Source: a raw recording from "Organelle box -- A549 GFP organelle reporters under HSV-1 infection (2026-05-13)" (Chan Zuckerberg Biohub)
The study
Live A549 human lung adenocarcinoma cells, each well carrying one of eight GFP-tagged organelle markers, are left uninfected or given mCherry-tagged herpes simplex virus 1 (HSV-1) at MOI 3, and imaged on a spinning-disk confocal every 3 h.

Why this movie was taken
It is one field of many in a collection pairing organelle reporters with infection; nobody chose it for what it shows. This well (C2) received virus; well D2, same marker, is the uninfected control. Top left: GFP-MAP4, a microtubule marker (maximum projection, which may not span the whole cell depth). Top right: label-free phase reconstructed from brightfield, one plane. Bottom left: the virus's mCherry, which fills infected cells, one plane. Bottom right: Hoechst (DNA), one plane. Eight frames, at 0, 3, 6, 9, 12, 15, 18 and 21 h after virus was added; 0.352 µm per pixel. Fluorescence is shown with gamma 0.7 and fixed contrast, and the brightest parts can saturate. Bleaching, drift and focus are uncorrected. Cells can move, divide or detach unseen between frames. Fields of one well may overlap and are not independent replicates.

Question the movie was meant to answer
Do the microtubule marker, cell shape, nuclear DNA and viral mCherry signal change over 21 h after virus is added, and if so when and in which cells?

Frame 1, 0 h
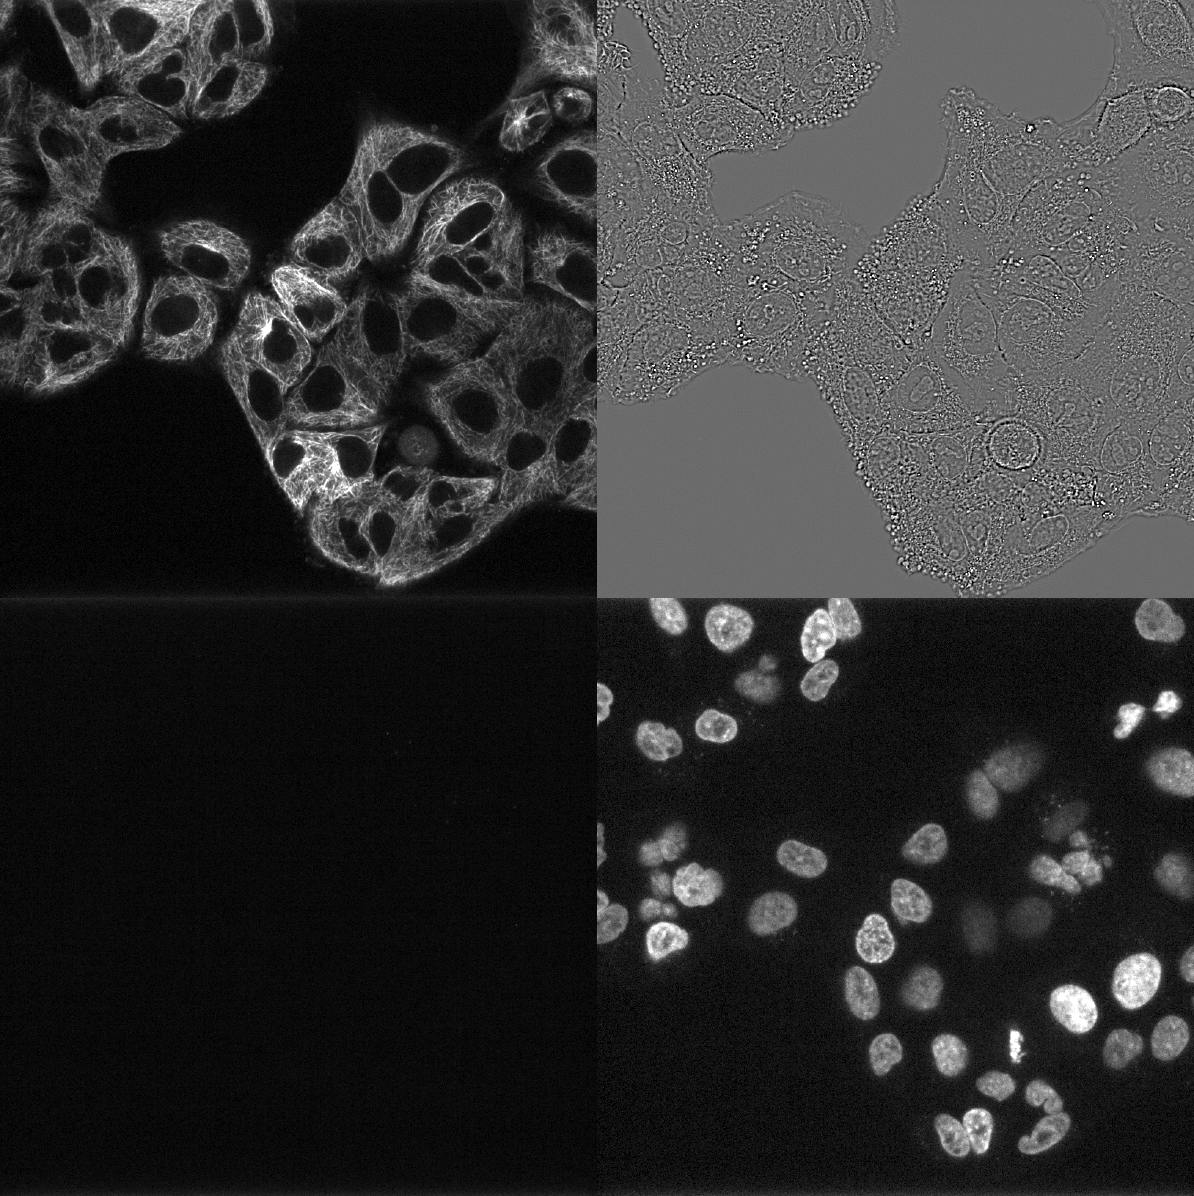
These A549 lung carcinoma cells grow as epithelial islands, each cell holding a microtubule network that organises its interior and carries cargo between its edge and nucleus. GFP-MAP4 binds along these microtubules, and Hoechst reports DNA. From other work, HSV-1 capsids ride dynein along microtubules to nuclear pores and release their DNA, which is transcribed and replicated in the nucleus; infection later rearranges microtubules and pushes host chromatin outward. The viral mCherry should therefore report viral gene expression, not entry itself. The experiment asks when, and in which cells, these changes appear.

At 0 h the cells look uninfected: there is no cellular mCherry, as expected before viral genes can be expressed. Most are spread flat, with dense filaments wrapping around nuclei that exclude MAP4, and reporter level varies from cell to cell. The population is cycling. One rounded cell has its chromosomes aligned in a metaphase plate seen edge-on, with MAP4 diffuse in the projected planes, and two small neighbours with compact DNA, one with a microtubule aster, are probably daughters finishing division. A few cells already carry lobed or fragmented nuclei, so such shapes cannot later be credited to the virus. The dimmest nuclei probably lie outside the single Hoechst plane.

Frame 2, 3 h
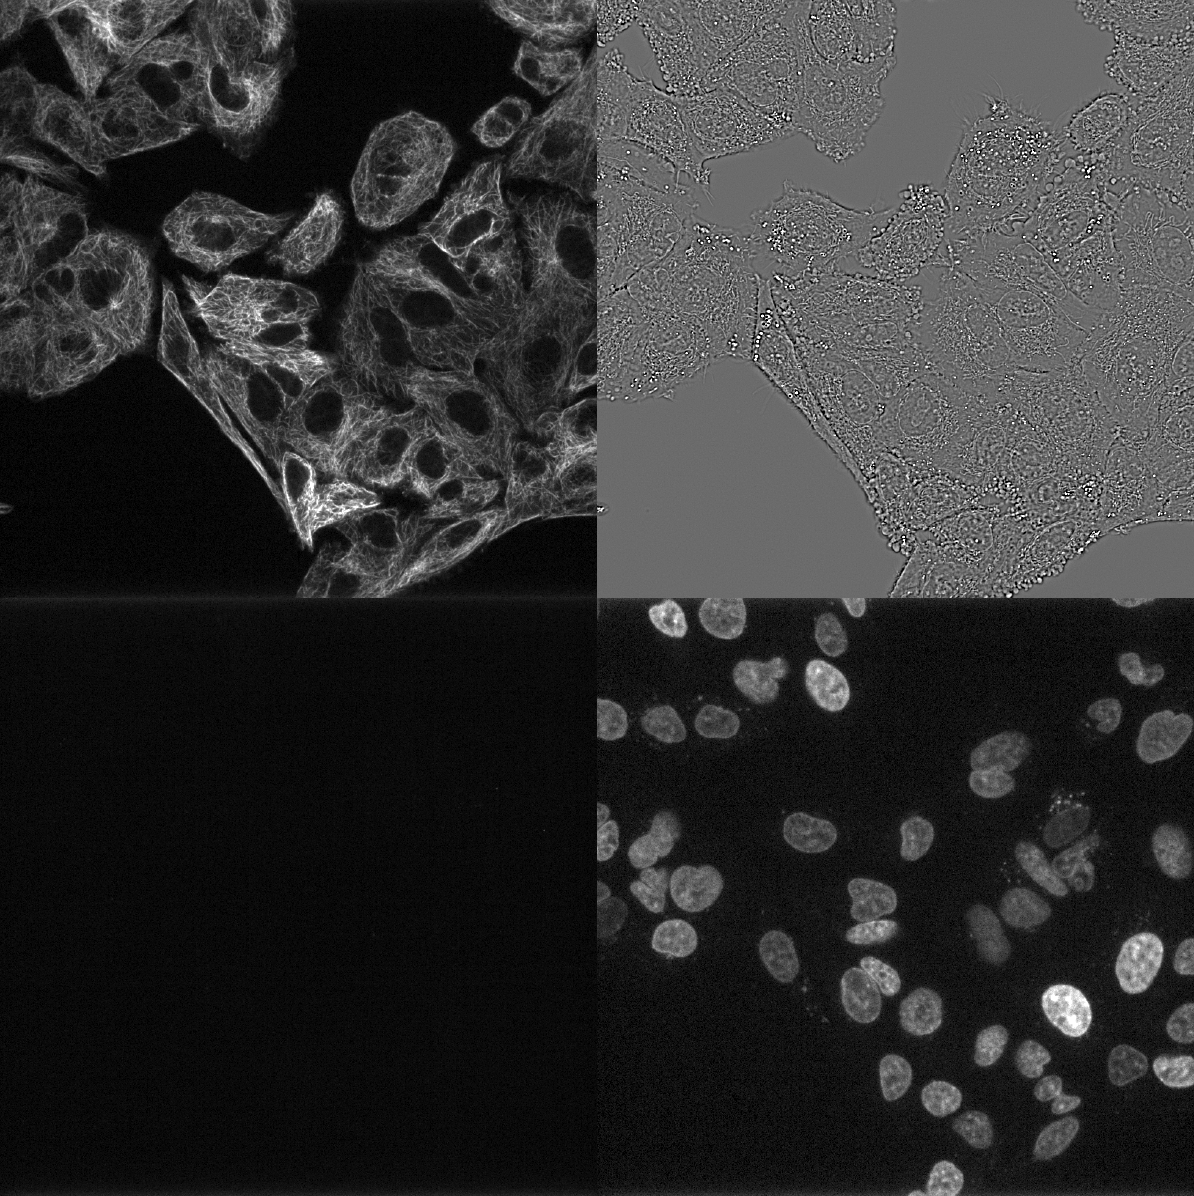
Any virus inside these cells is still in a phase the reporter cannot show. No cell has mCherry above background at 3 h, so reporter expression is undetectable; this does not tell us which cells have been entered. In other HSV-1 infections, immediate-early genes can already be active by now, but fluorescent protein must still accumulate and mature.

Meanwhile the cells behave like a motile, cycling epithelium. Cells at the island margin have moved and reshaped, one drawing out into a long spindle with microtubules aligned along its axis. Interphase arrays remain filamentous around the nuclei, with no general collapse.

The metaphase cell has left mitosis: its plate is gone, and two modest nuclei nearby are probably its daughters. The compact pair near the upper edge has decondensed its chromatin and rebuilt interphase microtubules, supporting the earlier reading of late division. Several blurred nuclei are now sharper, so their changed texture probably reflects focus rather than viral chromatin remodelling.

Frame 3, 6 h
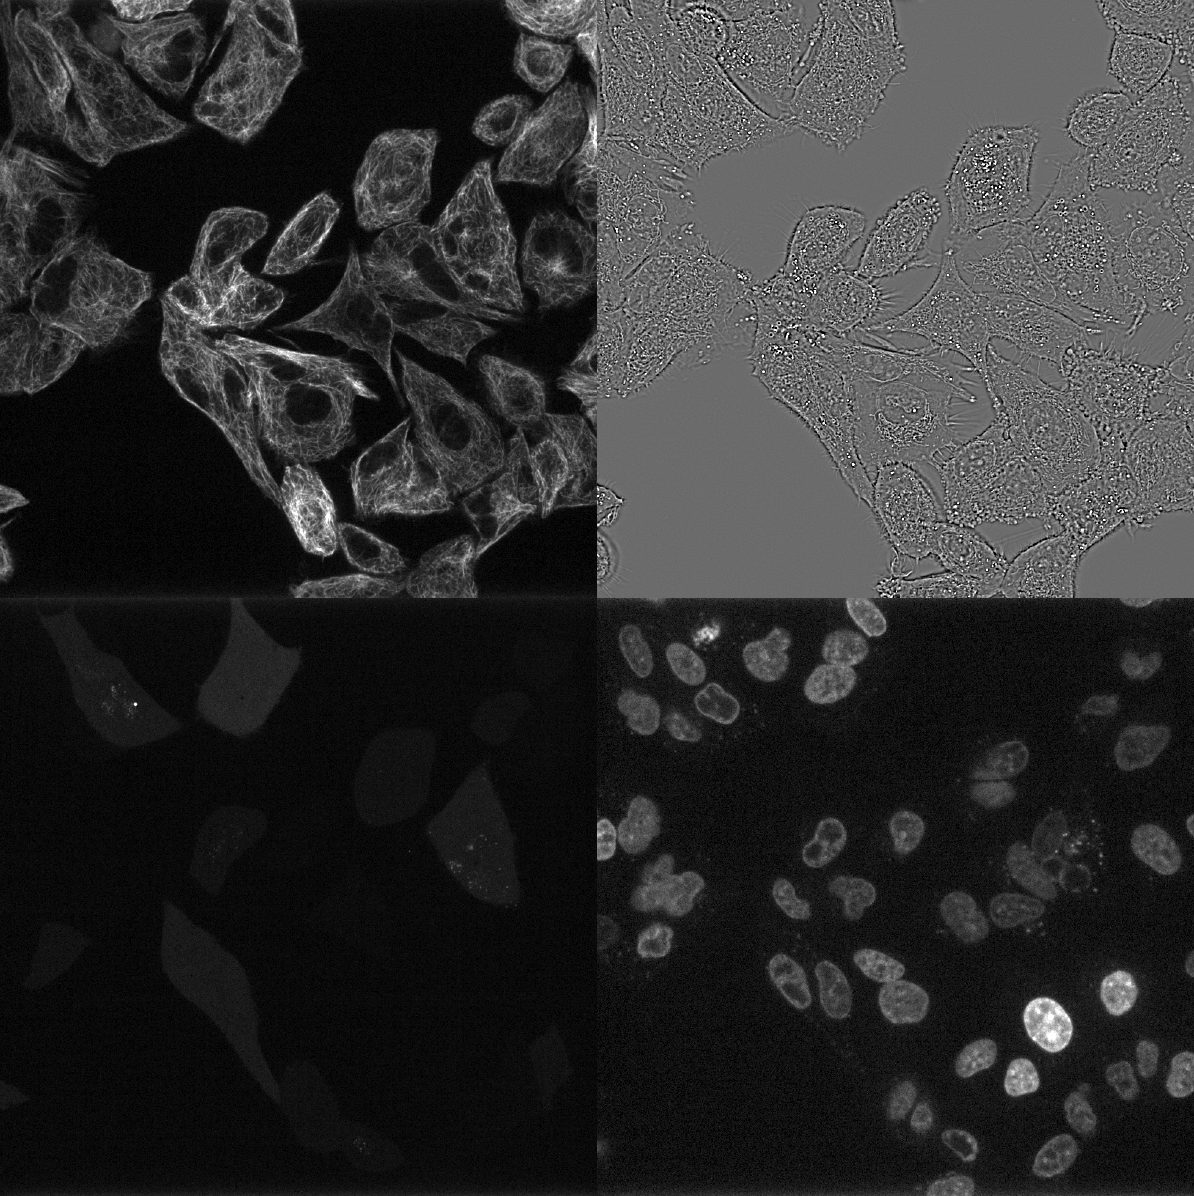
Viral gene expression has become detectable in a subset of cells. About a dozen cells now carry clear diffuse mCherry and a few more sit barely above background, at levels that differ from neighbour to neighbour, probably reflecting different genome doses and start times; onset differences of more than 3 h are usual even when infection is started together (PMC5671993). Some of these cells also contain mCherry puncta, whose identity is unclear.

Their nuclei are reorganising too. In several mCherry-positive cells, including the long marginal one, Hoechst has become a thin rim around dark interior spaces. Elsewhere, growing HSV-1 replication compartments displace host chromatin this way, so that is the likely cause, though a single plane cannot prove it. The bright binucleate positive cell near the top keeps granular chromatin, so reporter level and nuclear stage are not locked together.

Microtubules remain filamentous in positive cells. Many cells have narrowed and become angular, opening gaps in the MAP4 layer, and cells without clear mCherry do so too. Uninfected islands hold or gain cover over the same interval, so ordinary motility is a poor explanation; infection still below detection, or signals from infected neighbours, fits better. One rounded upper cell has clumped, bright DNA and diffuse MAP4: probably mitosis, though death is possible.

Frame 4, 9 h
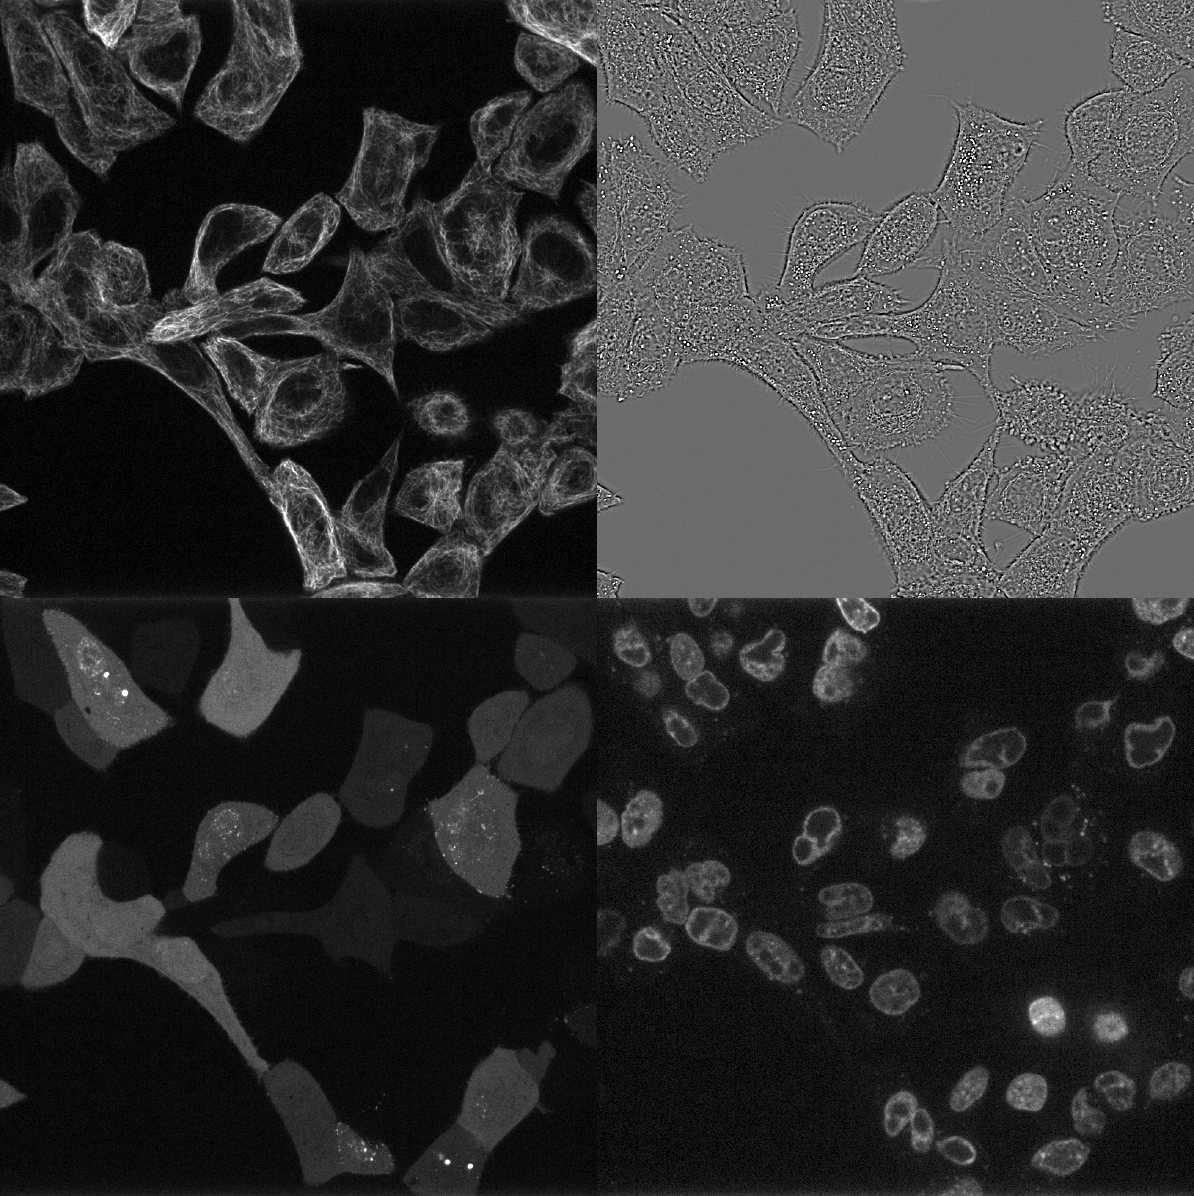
The infection is now in strong viral expression across much of the island. The first positive cells are far brighter, and mCherry-positive cells have roughly doubled to more than two dozen, consistent with an unsynchronised input infection more than spread from neighbours.

Nuclear remodelling has followed in many positive cells, which now show thin Hoechst rims around dark interiors. It does not keep step with the reporter: the very bright upper binucleate cell still has coarse chromatin with only small dark holes, whereas a much dimmer central cell already has one nucleus hollowed to a rim beside a second that stays granular. Several mCherry-negative nuclei also stay granular, which still links rims to viral replication compartments. In two positive cells mCherry puncta gather around the nucleus; their identity remains unknown.

The long marginal cell now runs without a visible mCherry boundary into a multinucleate neighbour that was undetectable at 6 h. The two have almost exactly the same mCherry level, and filaments appear to run from one into the other, so mixing of cytoplasm after viral glycoprotein-driven fusion is the likeliest reading, although overlap or independent infection is not excluded.

Positive cells keep filamentous microtubules, though some have narrowed. The tightest MAP4 contraction is around a bright-Hoechst, mCherry-negative nucleus, so contraction does not simply track reporter level.

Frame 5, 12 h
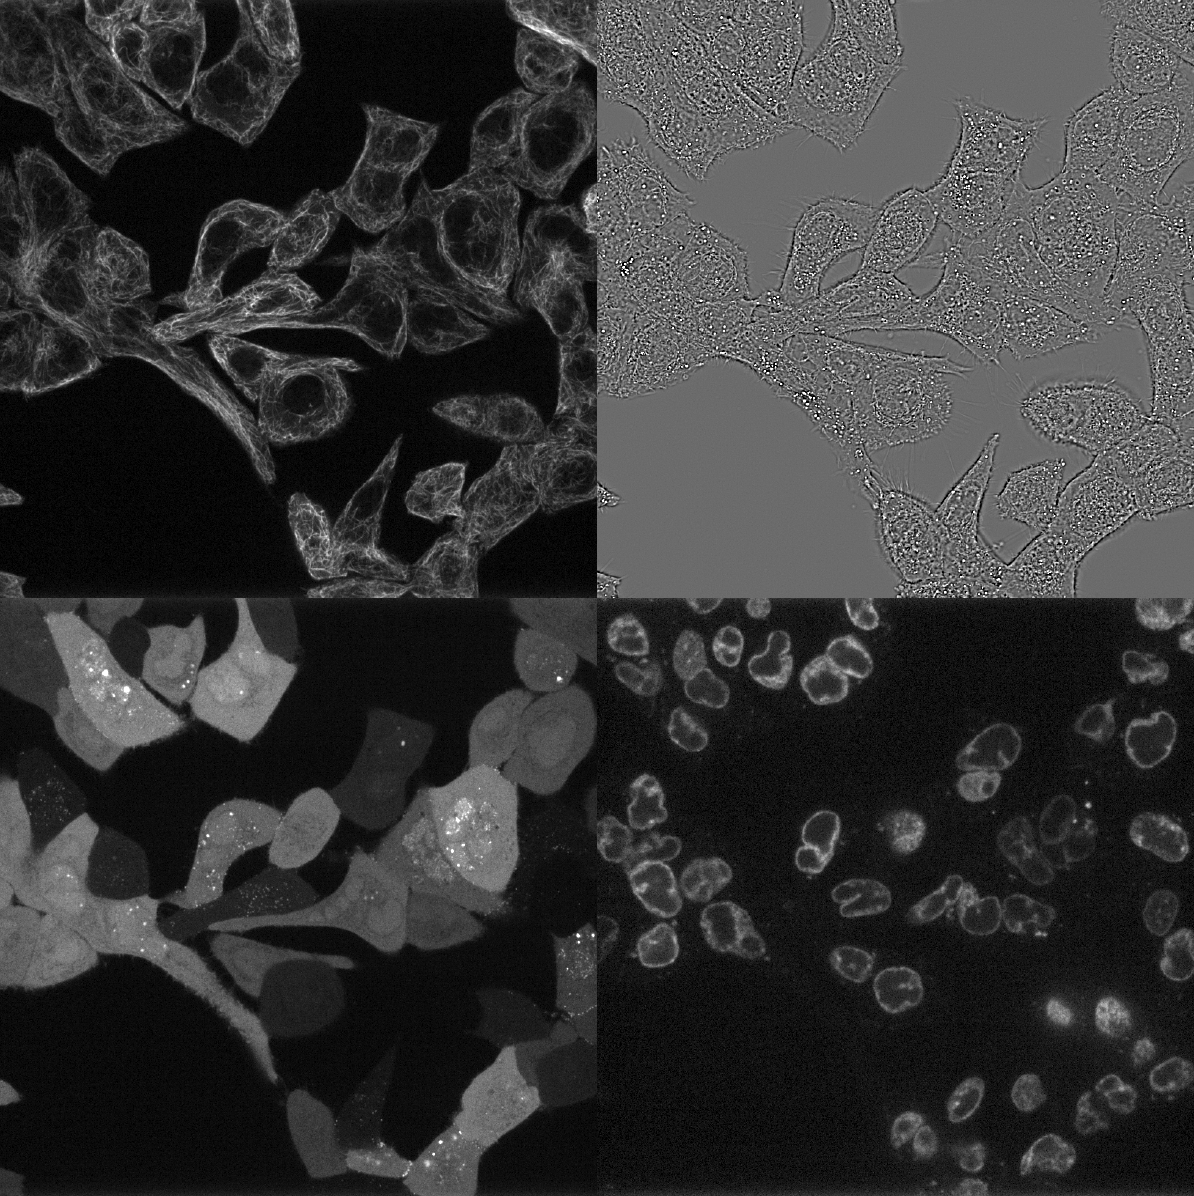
Infection has moved from a subset of cells to nearly the whole island. The early cells keep accumulating mCherry, and most cells that were negative at 9 h are now positive, many only dimly. These latecomers may be slow primary infections, or the first cells infected by progeny virus, which is plausible by 12 h. Small puncta in some barely positive cells could be captured particles or vesicles; in bright cells, puncta are larger and more numerous.

Hoechst rims now predominate, consistent with replication compartments enlarging, although some granular nuclei persist. The bright upper binucleate cell has only now acquired clear rims, hours after its mCherry became strong. In contrast, a cell with one large round nucleus has already lost its granular chromatin while its mCherry is still faint.

Microtubules survive but are rearranging. In one bright cell, the central filament focus has given way to an array skirting a large nuclear void. The long marginal cell has lost its contact with the cell below, leaving thin fibres as that neighbour contracts. The tightly contracted MAP4 array noted at 9 h is gone, with an extended array in its place, so that contraction probably reversed rather than marking death.

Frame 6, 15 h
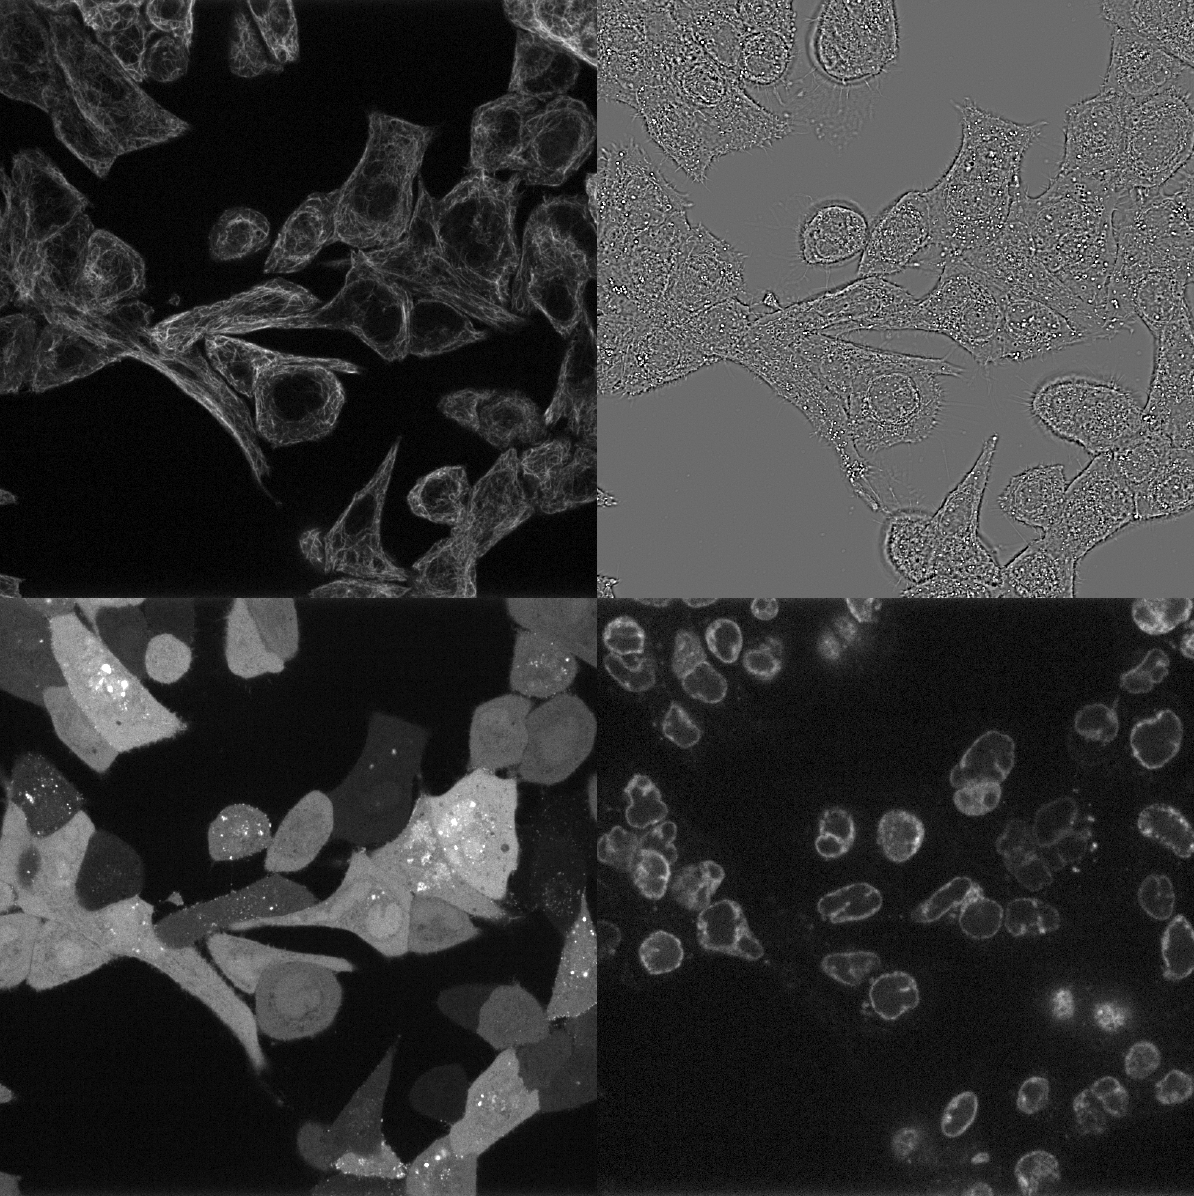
Infection is now weakening some cells' hold on the substrate. At least four mCherry-positive cells have rounded since 12 h. The arched cell has pulled in its long foot and become a small ball, apparently leaving a fragment beside its former neighbour; its nucleus keeps a Hoechst rim, which argues against mitotic rounding. The bright binucleate cell near the top has also rounded, leaving fine residue where it was spread; its nuclei are blurred, probably because they rose out of the Hoechst plane. A smaller bright cell beside it has become a disc around a rimmed nucleus, and the dimmer cell that had lost contact with the marginal cell has balled up too. This looks like herpesvirus cytopathic rounding, probably from lost adhesion and cytoskeletal remodelling. All four retain diffuse mCherry, so none has obviously lysed.

Rounding does not simply follow reporter level, since other very bright cells remain spread. Meanwhile several latecomers have brightened strongly, including the cell with the large round nuclear void, whose filaments now form a cage around it. Some dim cells have barely changed, so expression remains asynchronous. Rounded cells' microtubule arrays have contracted with them, while spread cells keep long filaments: reorganisation rather than general depolymerisation.

